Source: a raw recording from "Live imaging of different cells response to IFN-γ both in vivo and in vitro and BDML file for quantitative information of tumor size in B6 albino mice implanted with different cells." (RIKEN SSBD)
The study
Mouse tumour lines carry an interferon sensing probe. Here IFN-γ-responsive GAS elements drive an mCherry-Akaluc luciferase fusion; a constitutive PGK promoter drives nuclear Turquoise-GL, not shown here. Anaesthetised B6 albino mice bear subcutaneous BrafV600E melanoma cells, 6 days after implantation. Knockouts are in the implanted cells, not the hosts.

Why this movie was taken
It is one session from a cohort imaged repeatedly on successive days to compare reporter light between tumour genotypes; sessions are not independent replicates. Upper row: parental (left), Gnaq-/- (right). Lower row: Ifngr1-/- (IFN-γ receptor; left), Gnaq-/- Ifngr1-/- (right). Sides are inferred from the file note, probably three positions each; one upper position looks empty. Left panel: lit reference image, in which strong luminescence can also show. Right panel: luminescence of the same field, black-red-yellow-white, square-root scale, baseline-subtracted, lightly smoothed, fixed contrast not comparable between movies. 108 frames, 30 s apart, 0 to 53.5 min; frames 11-17 are black (pause, 4.5 to 8.4 min). AkaLumine-HCl (100 µL, 5 mM) was injected intraperitoneally at about 5 min, inferred to be during the pause; exact times per mouse are unknown. Light depends on substrate supply, tumour size and depth. Nominally 500 µm per pixel, unverified.

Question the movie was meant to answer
Where does luminescence appear, how does it change over the session, and does it differ between positions and genotypes?

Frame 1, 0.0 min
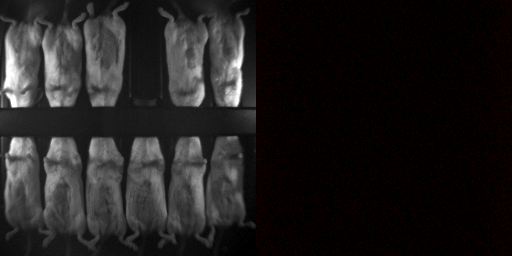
Eleven anaesthetised mice lie with their noses at the central bar, each carrying implanted BrafV600E melanoma cells that act as sensors of interferon-γ. In tumours, activated T cells and NK cells are the usual source of this cytokine. It binds the IFNGR1/IFNGR2 receptor on a melanoma cell, JAK1 and JAK2 phosphorylate STAT1, and STAT1 dimers bind the GAS elements, driving mCherry-Akaluc. Akaluc protein builds up over hours, so it stores a record of recent signalling. Light also requires AkaLumine, ATP and oxygen.

Cells lacking Ifngr1 should be deaf to IFN-γ, so any light they emit would reflect promoter leak or other STAT-activating cytokines. Gnaq encodes Gαq, a G-protein subunit coupling receptors to phospholipase C; its loss tests whether that pathway alters the response. Host immune cells keep both genes. With the gap in the upper row, the inferred layout gives three parental, two Gnaq-/-, three Ifngr1-/- and three double-knockout mice.

No animal emits luminescence above background now, as expected before substrate injection. This darkness says nothing about how much Akaluc the tumours already hold. Once AkaLumine arrives, changes over minutes will probably reflect mainly its delivery and consumption rather than new transcription.

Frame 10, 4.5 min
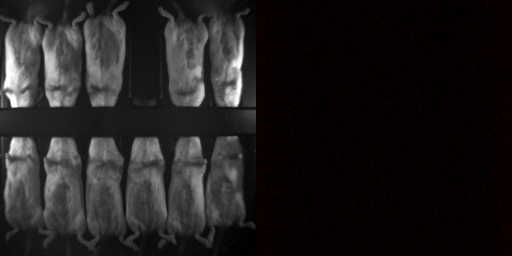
The tumours still emit no detectable light at any position or in any genotype over these 4.5 minutes, and the anaesthetised mice hold their posture. The likely reason is that Akaluc has no substrate to oxidise: even a tumour rich in the enzyme stays dark without AkaLumine.

The flat baseline adds one point. This cohort is imaged on successive days, so AkaLumine left from an earlier session could have kept tumours glowing, but no such changing or patchy glow appears. A weak, steady one could have been removed by baseline subtraction. Small-molecule luciferins are generally cleared within hours, which fits.

Genotypes therefore cannot be compared yet. Light that appears after the pause can be attributed to newly supplied substrate meeting Akaluc already made, with its timing probably set first by uptake from the peritoneum into the blood and by each tumour's perfusion.

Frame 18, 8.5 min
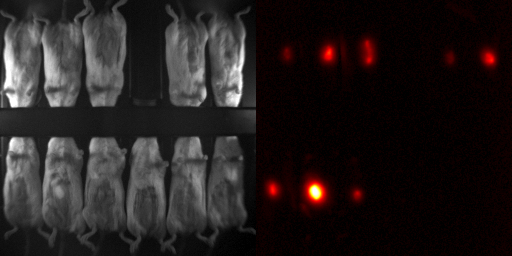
AkaLumine has reached Akaluc-containing melanoma cells in eight of the eleven mice, giving compact foci on the trunk rather than a whole-abdomen glow. The mice have shifted slightly, consistent with handling for injection. Light appearing within minutes of substrate means the enzyme was already there, since transcription and translation would take longer. The substrate probably crossed the peritoneum into blood and then perfused the tumours.

All three parental and both Gnaq-/- tumours glow, so losing Gαq alone does not abolish reporter light. Unexpectedly, all three Ifngr1-/- tumours glow too, and one is the brightest of all, visible even in the lit image. If the inferred sides are right, GAS activity here cannot depend wholly on IFN-γ reception; type I interferon, other STAT-activating cytokines or promoter leak could supply it. The three double-knockout tumours remain dark, from low reporter, late substrate or small tumours. Such early brightness, varying widely within genotypes, cannot yet rank them.

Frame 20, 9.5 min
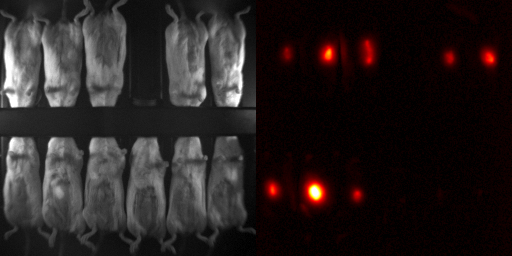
AkaLumine is still loading every tumour whose light can be measured. Over this minute the inner Gnaq-/- tumour, the faintest of the eight, brightens about sixfold and the middle parental tumour doubles, while the other parental, Gnaq-/- and Ifngr1-/- tumours gain roughly 20 to 80%. The brightest Ifngr1-/- core is at the top of the display, but its whole glow still grows by about a tenth. Such a fast, general rise most likely reflects substrate arriving at stored Akaluc. Differences in injection time, peritoneal uptake or tumour perfusion could explain why the mice are out of step, so the inner Gnaq-/- tumour's initial dimness was partly a matter of timing, not necessarily genotype.

The elongated parental tumour has brighter ends, the headward one strongest, perhaps from uneven cell density, perfusion or depth. Among the double-knockouts, one compact speck now emerges on each trunk where there was almost nothing a minute ago. A rise in step with the other tumours suggests weak Akaluc light, although it is still close to noise.

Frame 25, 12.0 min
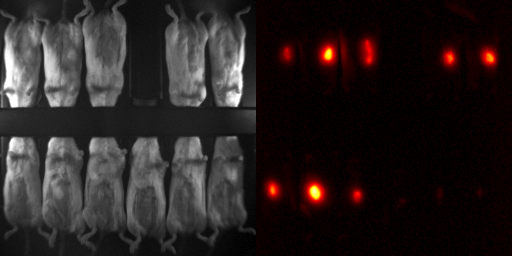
The tumours are now on different parts of the AkaLumine time course. The brightest Ifngr1-/- tumour has passed its peak: its total glow has fallen by about a third since 9.5 min, and its patch in the lit view fades too. Akaluc probably turns over too slowly to explain this, so falling local substrate, product inhibition or limited oxygen or ATP is likelier. Its early lead may partly reflect fast delivery, perhaps because some AkaLumine was injected close to the tumour. In another mouse study, Akaluc cells given intraperitoneal AkaLumine also peaked within minutes and then dropped rapidly (PMC8803776).

Every other tumour is still loading. The inner Gnaq-/- tumour has quadrupled to about three quarters of its genotype partner, the outermost parental has doubled, and the rest have gained roughly 40 to 70%.

The double-knockout specks have also brightened, three- to fourfold, without moving. Compact spots that rise with substrate look like weak Akaluc output, so late substrate alone no longer explains their dimness. Low reporter or few tumour cells is more plausible, but without tumour size the genotype effect remains open.

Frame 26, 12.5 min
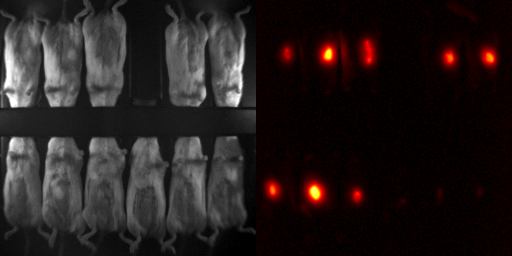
AkaLumine is still accumulating in several tumours, although 30 seconds shows only small steps. The inner Gnaq-/- tumour gains almost a tenth and the outermost and elongated parental and innermost Ifngr1-/- tumours a few percent, continuing earlier rises. The brightest Ifngr1-/- core loses about 4%, more than its flicker. Delivery and reaction are therefore not yet in balance in most mice, and brightness still reflects perfusion and depth as well as reporter content. Thirty seconds is too short for new GAS-driven transcription to add detectable enzyme.

The double-knockout foci stay faint and in place. The faint streaks along other bodies need a different explanation: the one on the flank of the brightest Ifngr1-/- mouse has risen and fallen in proportion to its tumour, and the one beside the middle parental tumour has grown with that tumour. They are probably tumour light scattered through tissue or falling on nearby fur. The double-knockout specks have no bright tumour on their own trunks or immediately next to two of them, and they have brightened since 9.5 min, which supports Akaluc as their source.

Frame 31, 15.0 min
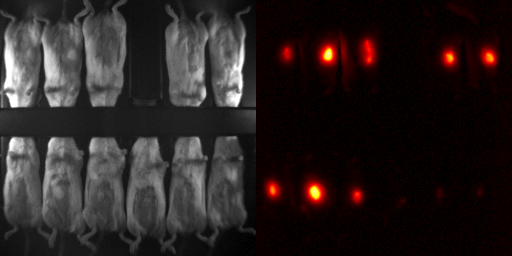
Most tumours keep loading AkaLumine over these 2.5 minutes rather than holding steady. The inner Gnaq-/- tumour brightens by more than 40% and overtakes its partner, whose output barely changes. Later substrate arrival in the inner tumour fits this, so their early difference says little about reporter content. The middle parental tumour gains about a fifth, as do the outermost parental and innermost Ifngr1-/- tumours or slightly more.

The brightest Ifngr1-/- tumour stopped falling near 13.5 min and has since risen slightly. It still emits the most light in total, but the middle parental core is now as bright as its core. An early local or rapid supply followed by slower delivery from blood could produce this dip and recovery, as could partial relief of product inhibition.

The double-knockout foci have brightened by roughly 40 to 50%, so they too are loading. Their compact shape, fixed position and steady rise fit Akaluc light from tumour cells, though it remains far below that of the Ifngr1-/- tumours. The streaks along other bodies and a hind limb are more diffuse and follow the bright tumours near them.

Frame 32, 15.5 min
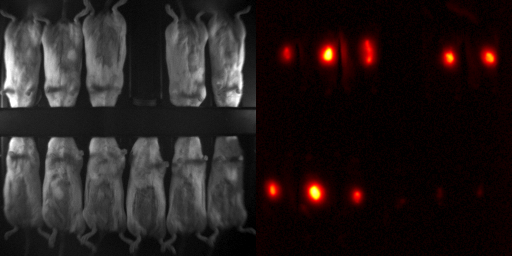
AkaLumine delivery still outpaces loss in the slower tumours, while the two brightest are close to a plateau. Over these 30 seconds the inner Gnaq-/- tumour gains about 6% and now exceeds its partner, and the innermost Ifngr1-/- and elongated parental tumours gain 5 to 8%. The brightest Ifngr1-/- and middle parental cores are level within flicker, although the Ifngr1-/- tumour's broader glow keeps its total output ahead. The mice look slightly darker in the lit view, but this is a lighting change rather than a loss of skin perfusion, and the tumour light does not follow it.

The elongated parental tumour keeps its brighter ends. A pattern that has lasted this long could come from uneven cell density or depth, but with the whole tumour still loading, slow delivery to its middle is not excluded.

The double-knockout specks change no more than their noise in this short step. They also ignore the dimming of the lamp, as light made by tumour cells should.

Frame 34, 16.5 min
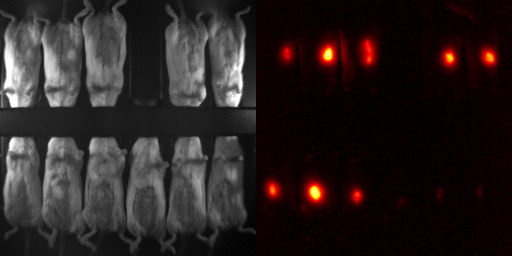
Slower tumours are still loading AkaLumine over this minute. The inner Gnaq-/- and outermost parental tumours gain about 15%, and the elongated parental and innermost Ifngr1-/- tumours about 10%. The brightest Ifngr1-/- and middle parental tumours, both visible as pale patches in the lit view, change only within flicker and have equally bright cores. The Ifngr1-/- one has recovered about 7% since its low at 13.5 min, so its supply was renewed after the early fall, perhaps by slower delivery from blood.

The three Ifngr1-/- tumours are out of step: one has recovered from a fall, the outermost has stopped rising and the innermost is still loading. Their unequal output therefore still contains timing as well as tumour cell number, depth, perfusion and reporter content. The parental tumours vary too, so this spread must be weighed before brightness is credited to a gene.

The middle and outermost double-knockout foci also gain about 10%, while the innermost is flat. They remain compact and very dim, as expected of a small Akaluc content receiving substrate.

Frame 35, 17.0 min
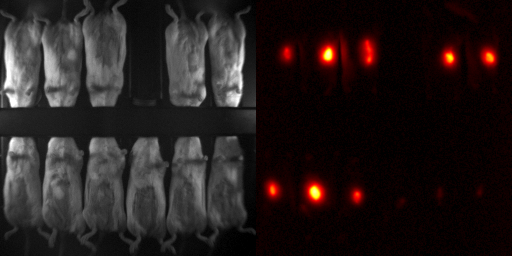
Most tumours change little in these 30 seconds, but the inner Gnaq-/- tumour gains another 4%, beyond its flicker, so AkaLumine is still loading there. The middle parental core edges up and is slightly brighter than that of the early-leading Ifngr1-/- tumour. The elongated parental tumour keeps its brighter ends. The interval is too short for new GAS-driven transcription to add detectable enzyme.

The faint streaks along the upper-row mice do not change measurably apart from the tumours. The clearest lies on the flank facing the middle parental tumour and has risen with it since injection, with the dark band beside it being the gap between two bodies. It is therefore better read as tumour light falling on a neighbour's fur than as posture or breathing against the subtracted baseline.

The three double-knockout specks hold within noise over this step. They are compact, lie away from the bright tumours and have brightened over the past minutes, which fits weak Akaluc output of their own.

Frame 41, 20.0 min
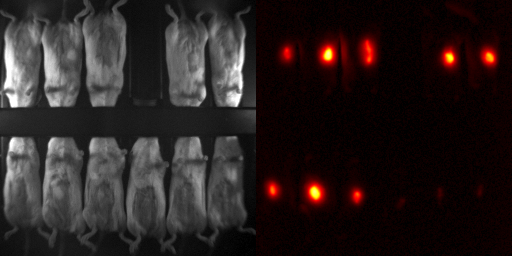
The tumours cross over in these three minutes as some pass their peak while others keep loading AkaLumine. The inner Gnaq-/- tumour gains about 16%, and its partner, the outermost parental and the innermost Ifngr1-/- tumours about 10 to 15%. Meanwhile the brightest and outermost Ifngr1-/- tumours each lose about 8%, and the middle parental tumour has fallen about 7% after peaking near 17.5 min. The early leader is therefore falling again after its brief recovery, and its core is now below the middle parental one. Local substrate loss outpacing resupply, or product inhibition, could explain these falls.

The double-knockout foci complete their loading: the innermost is still rising, while the middle and outermost have levelled off at several times their 9.5-minute output. They sit at about the same trunk level as the neighbouring Ifngr1-/- foci, which matches a shared implantation site. With that position, a smooth rise from near zero makes weak tumour light much the best explanation. Their plateau is still roughly fiftyfold below the faintest Ifngr1-/- core.

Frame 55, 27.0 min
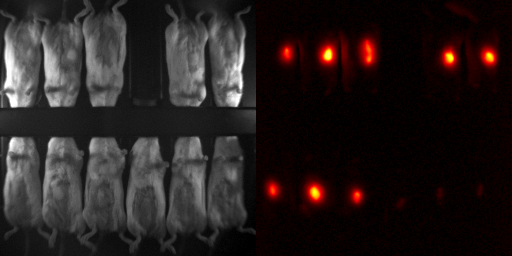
The tumours diverge over these seven minutes. The brightest and outermost Ifngr1-/- tumours each lose about a fifth of their core light, while the outermost parental gains about two thirds, and the outer Gnaq-/- and elongated parental tumours about 30%. The inner Gnaq-/- tumour peaks near 23.5 min and then holds, and the middle parental drifts down about 6%. The early leader's core fell below the inner Gnaq-/- core at about 24 min and is now level with the outer one, and its total output has dropped below the middle parental's.

This loss fits AkaLumine leaving a tumour or being consumed faster than blood replaces it, although product inhibition or limited oxygen could contribute. Akaluc breakdown or falling GAS activity would probably take longer to show. The innermost Ifngr1-/- tumour is still rising slightly, so the fade is not a shared effect of losing Ifngr1. Brightness ranking depends on when it is read.

The double-knockout foci follow substrate too: the innermost reaches its peak, while the middle and outermost have begun to fall, by about 10 to 15%.

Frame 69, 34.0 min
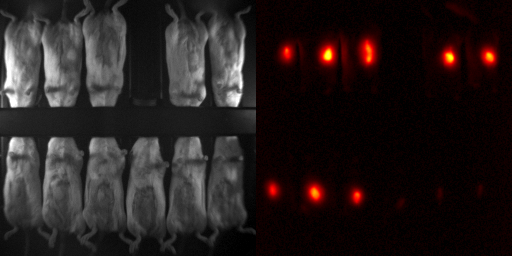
Substrate loss now dominates in most tumours. The early-leading and outermost Ifngr1-/- tumours each lose about a third of their core light over these seven minutes, the outer Gnaq-/- about a fifth, the middle parental about a tenth and the inner Gnaq-/- slightly less. Only the elongated parental tumour still gains, by about 10%, while the outermost parental and innermost Ifngr1-/- tumours are near plateau. The early leader's core is now clearly dimmer than both Gnaq-/- cores, and the Gnaq-/- pair is no longer matched. The square-root display makes such losses look small.

A smooth decline without a shift in position fits tumours running down their local AkaLumine as blood levels fall, with product inhibition or limited oxygen possibly adding to it. Loss of Akaluc protein could contribute but would probably be slower. An early, high peak followed by a long fall suggests that the leader received substrate quickly. Its lead was partly kinetic, and a single time point would give a misleading genotype ranking.

The double-knockout foci each dim by roughly a quarter, clearing like other tumours, as Akaluc light should.

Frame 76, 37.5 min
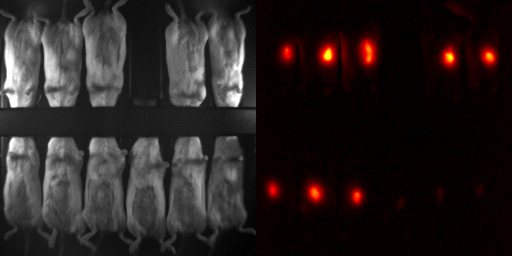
The early-leading Ifngr1-/- tumour loses another sixth of its core light in 3.5 minutes and drops below the elongated parental core, having already fallen below the middle parental and both Gnaq-/- ones. The Gnaq-/- tumours and the outermost Ifngr1-/- tumour also fade, by about 6 to 9%. The middle parental changes little, and the elongated parental and innermost Ifngr1-/- tumours gain slightly. Because some tumours rise while others fall, lower lamp or camera sensitivity cannot explain the losses. Local AkaLumine loss outpacing resupply remains the likeliest cause, perhaps with product inhibition.

The early leader's total output has lost rank as well as its core: its summed glow is now below those of both Gnaq-/- tumours and of the middle and elongated parental tumours. Core size and light spread in overlying tissue therefore do not hide a continuing lead.

The three Ifngr1-/- tumours still follow different courses, which argues against a decline shared by that genotype. The double-knockout foci keep clearing, losing about 8 to 16%.

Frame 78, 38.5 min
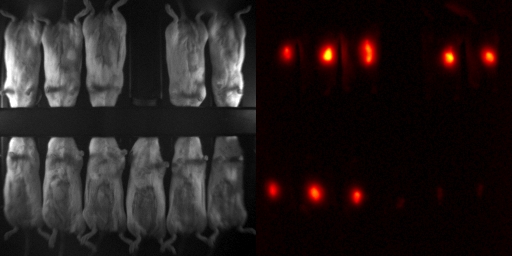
The early-leading Ifngr1-/- tumour keeps running down even over one minute, losing about 6% of its core light, well beyond its flicker. The outer Gnaq-/- tumour loses about 8%, while the middle parental, inner Gnaq-/- and innermost Ifngr1-/- tumours stay nearly flat. AkaLumine loss therefore exceeds resupply in some mice and nearly matches it in others. The early leader's core stays below the middle and elongated parental and both Gnaq-/- cores, so the reversed order is not momentary flicker.

The Gnaq-/- pair has separated: the outer core is now about 30% dimmer than the inner. Tumours of one genotype thus continue to differ in substrate timing.

The elongated parental tumour keeps two brighter ends, but its middle is now about 80% as bright as they are, compared with about 65 to 70% just after injection, and its tailward end has caught up with the headward one. Part of the early pattern therefore probably reflected slower delivery to those regions, with the remaining dip from cell density, perfusion or depth.

The double-knockout foci stay in place, changing no more than noise over this minute.

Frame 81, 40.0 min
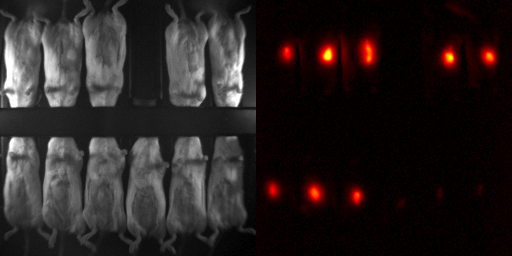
The early-leading Ifngr1-/- tumour is still losing light, about 5% in 1.5 minutes, and the outer Gnaq-/- and outermost Ifngr1-/- tumours fall by 5 to 10%. These small steps continue the decline of recent minutes, so AkaLumine loss still exceeds resupply in those mice. The middle parental, inner Gnaq-/- and innermost Ifngr1-/- tumours hold within flicker, so not every tumour is clearing at the same rate.

In the lit view the middle parental tumour still shows as a pale patch, while the early-leading Ifngr1-/- tumour no longer stands out clearly from its skin. This agrees with the reversed order of their cores, and fits a tumour whose substrate supply peaked early and has since run down.

The innermost double-knockout focus keeps its oblique, slightly drawn-out shape, probably the outline of a small implant. All three foci are marginally fainter, within noise over this interval but in the direction of their recent clearance.

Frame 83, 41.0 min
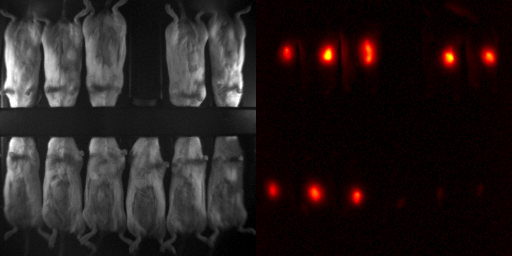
Several tumours continue to clear AkaLumine over this minute. The early-leading Ifngr1-/- and outer Gnaq-/- cores each lose about 5%, the outermost Ifngr1-/- about 8%, and the middle parental core about 9%, its largest recent drop. The inner Gnaq-/- and innermost Ifngr1-/- tumours do not change, so supply and use are close to balanced there. One minute cannot show whether the middle parental tumour has entered a lasting fall or was briefly dimmed by skin movement.

The lit view darkens slightly, most clearly on the upper-row mice. This is probably a lamp change rather than altered skin perfusion, because the inner Gnaq-/- tumour in the same row holds its light.

The double-knockout foci remain faint and in place, with no brightening, so they are not receiving substrate late. Together with their slow fall over the preceding minutes, this fits small amounts of Akaluc already past their substrate peak.

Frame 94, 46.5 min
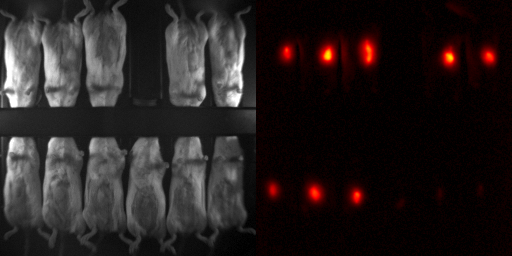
AkaLumine is now running down across most mice. Over 5.5 minutes the outer Gnaq-/- core loses about a third, the outermost Ifngr1-/- more than a quarter, the early-leading Ifngr1-/- about a fifth and the middle parental and inner Gnaq-/- cores about 15%. The elongated parental and innermost Ifngr1-/- tumours lose only 7 to 8%. A fall in every genotype fits declining substrate in blood, with product inhibition a possible contributor, and the different rates probably reflect how each tumour exchanges substrate with blood.

The order changes again: the outer Gnaq-/- core has fallen below the elongated parental one, and the early leader's core is now slightly below that of the innermost Ifngr1-/- tumour, although its glow remains broader and its total larger. This convergence within one genotype suggests that much of the early gap was kinetic.

The double-knockout foci dim by about a fifth to a quarter, close to the middle of the range for the bright tumours. The streaks on nearby fur fade as well because they carry tumour light. Parallel clearance supports weak Akaluc output at the double-knockout sites.

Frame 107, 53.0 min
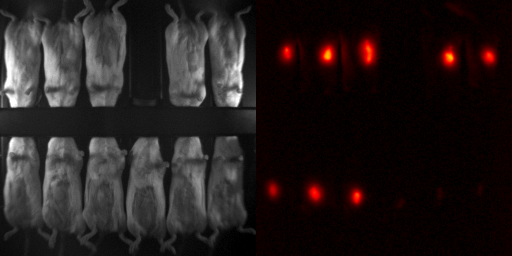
Substrate is still falling across mice. Over 6.5 minutes the early-leading and outermost Ifngr1-/- cores lose a fifth or slightly more, the middle parental about 18%, and both Gnaq-/- and the elongated parental cores about 13%. The innermost Ifngr1-/- tumour holds and is now clearly brighter at its core than the former leader, with a similar total; the outermost parental also holds within its flicker. The middle parental and inner Gnaq-/- cores have become equal. Declining AkaLumine in blood, exchanged at different rates by each tumour, remains the likeliest cause.

The sharpest contrast is the one kinetics has not erased. The double-knockout foci loaded and are now clearing, losing another fifth or so in this interval, yet they never came near the Ifngr1-/- tumours. One guess is that reporter activity without IFNGR1 needs Gαq. However, fewer surviving tumour cells, clonal differences in reporter content or a wrong side assignment would look the same. Constitutive Turquoise-GL light or tumour size would help separate these.

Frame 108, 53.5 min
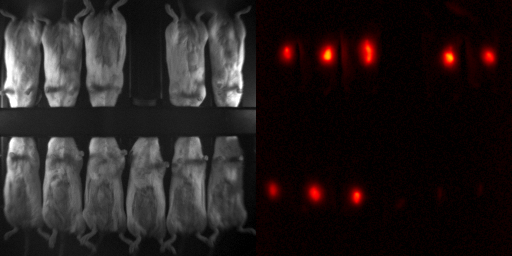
The tumours hold their output over the session's last 30 seconds: all eight bright foci keep their places and approximate brightness. The slow fall in AkaLumine seen across most mice would not show in so short a step.

The double-knockout foci are unchanged within noise, and so are the streaks along the upper-row mice, although the lit view brightens. Neither follows the lamp, so leftover illumination is an unlikely source for either. The streaks are best read as bright tumours lighting nearby fur. The double-knockout foci rose from near zero after injection, peaked and have since cleared to about a quarter to a third of their maximum, which fits a small amount of Akaluc in the implanted cells.

The session therefore ends with Ifngr1-/- tumours still glowing without their IFN-γ receptor, if the sides are right, and with real but very weak double-knockout light. Whether that weakness reflects low GAS activity or few tumour cells remains open.

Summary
BrafV600E melanoma cells carry a GAS-driven Akaluc reporter: STAT1 activated by IFN-γ, or other STAT inputs, builds up enzyme that glows once AkaLumine arrives. The tumours were dark from 0 to 4.5 min, before substrate. By 8.5 min, all three parental, both Gnaq-/- and all three Ifngr1-/- tumours glowed, too soon for newly transcribed enzyme, so Akaluc was already stored.

The tumours then loaded and cleared substrate on different schedules. The brightest Ifngr1-/- tumour peaked by about 9.5 min, fell by over a third, recovered slightly from 13.5 to 16.5 min and then declined to the end. The outermost Ifngr1-/- tumour peaked near 15 min, the middle parental near 17.5, both Gnaq-/- near 24, the outermost parental near 33 and the elongated parental near 38; the innermost Ifngr1-/- reached a plateau from about 25 min. The early leader's core fell below the middle parental by 17 min, the inner Gnaq-/- by 24 and the outer Gnaq-/- by 28. By the last ten minutes most tumours were fading. The double-knockout positions gave very weak light that rose from near zero, peaked at about 19 to 26 min and fell to a quarter to a third of its maximum.

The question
The movie answers this partly. Where and when are clear: eight bright and three very faint compact trunk foci, all dark or at baseline before injection, each following its own course. Parental, Gnaq-/- and Ifngr1-/- tumours overlap in brightness and their order changes repeatedly, so no ranking among them is supported. The three double-knockout foci are the only consistent group difference, with cores peaking roughly fiftyfold below the faintest Ifngr1-/- core. The same positions are also dimmest on days 3 and 4 of this cohort and in the May day 6 session, but by margins from about two- to fortyfold, and repeated sessions are not independent. With two or three mice per group, inferred sides and no tumour size or constitutive signal, the difference cannot be credited to reduced GAS activity.

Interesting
1. Ifngr1-/- tumours glow brightly while double-knockouts barely do. STAT1 homodimers can act on GAS in response to all types of interferon (PMC5985295), so receptor-independent input is possible, and Gαq might support it, but fewer cells or clonal differences would look the same. The contrast is clear; the mechanism is a guess. Test by normalising to Turquoise-GL, restoring Gnaq, and blocking type I interferon receptors or JAK.

2. Peak times range from about 9 to 38 min among mice injected in one pause, and two Ifngr1-/- tumours fade while the third holds. This could mean fast versus slow AkaLumine exchange, with product inhibition possibly adding to the fall. I am sure of the divergence, moderately sure of substrate kinetics. Test with timed intravenous dosing, a second dose and a perfusion tracer.

3. The elongated parental tumour starts with two bright ends, the headward one stronger. Its middle rises from about two thirds to nearly nine tenths of the ends, and its tailward end overtakes the headward one. Parts of it may receive substrate late; skin movement could contribute. Confidence in the change is high, in its cause low to moderate. Test with vessel and hypoxia staining alongside mCherry in sections.

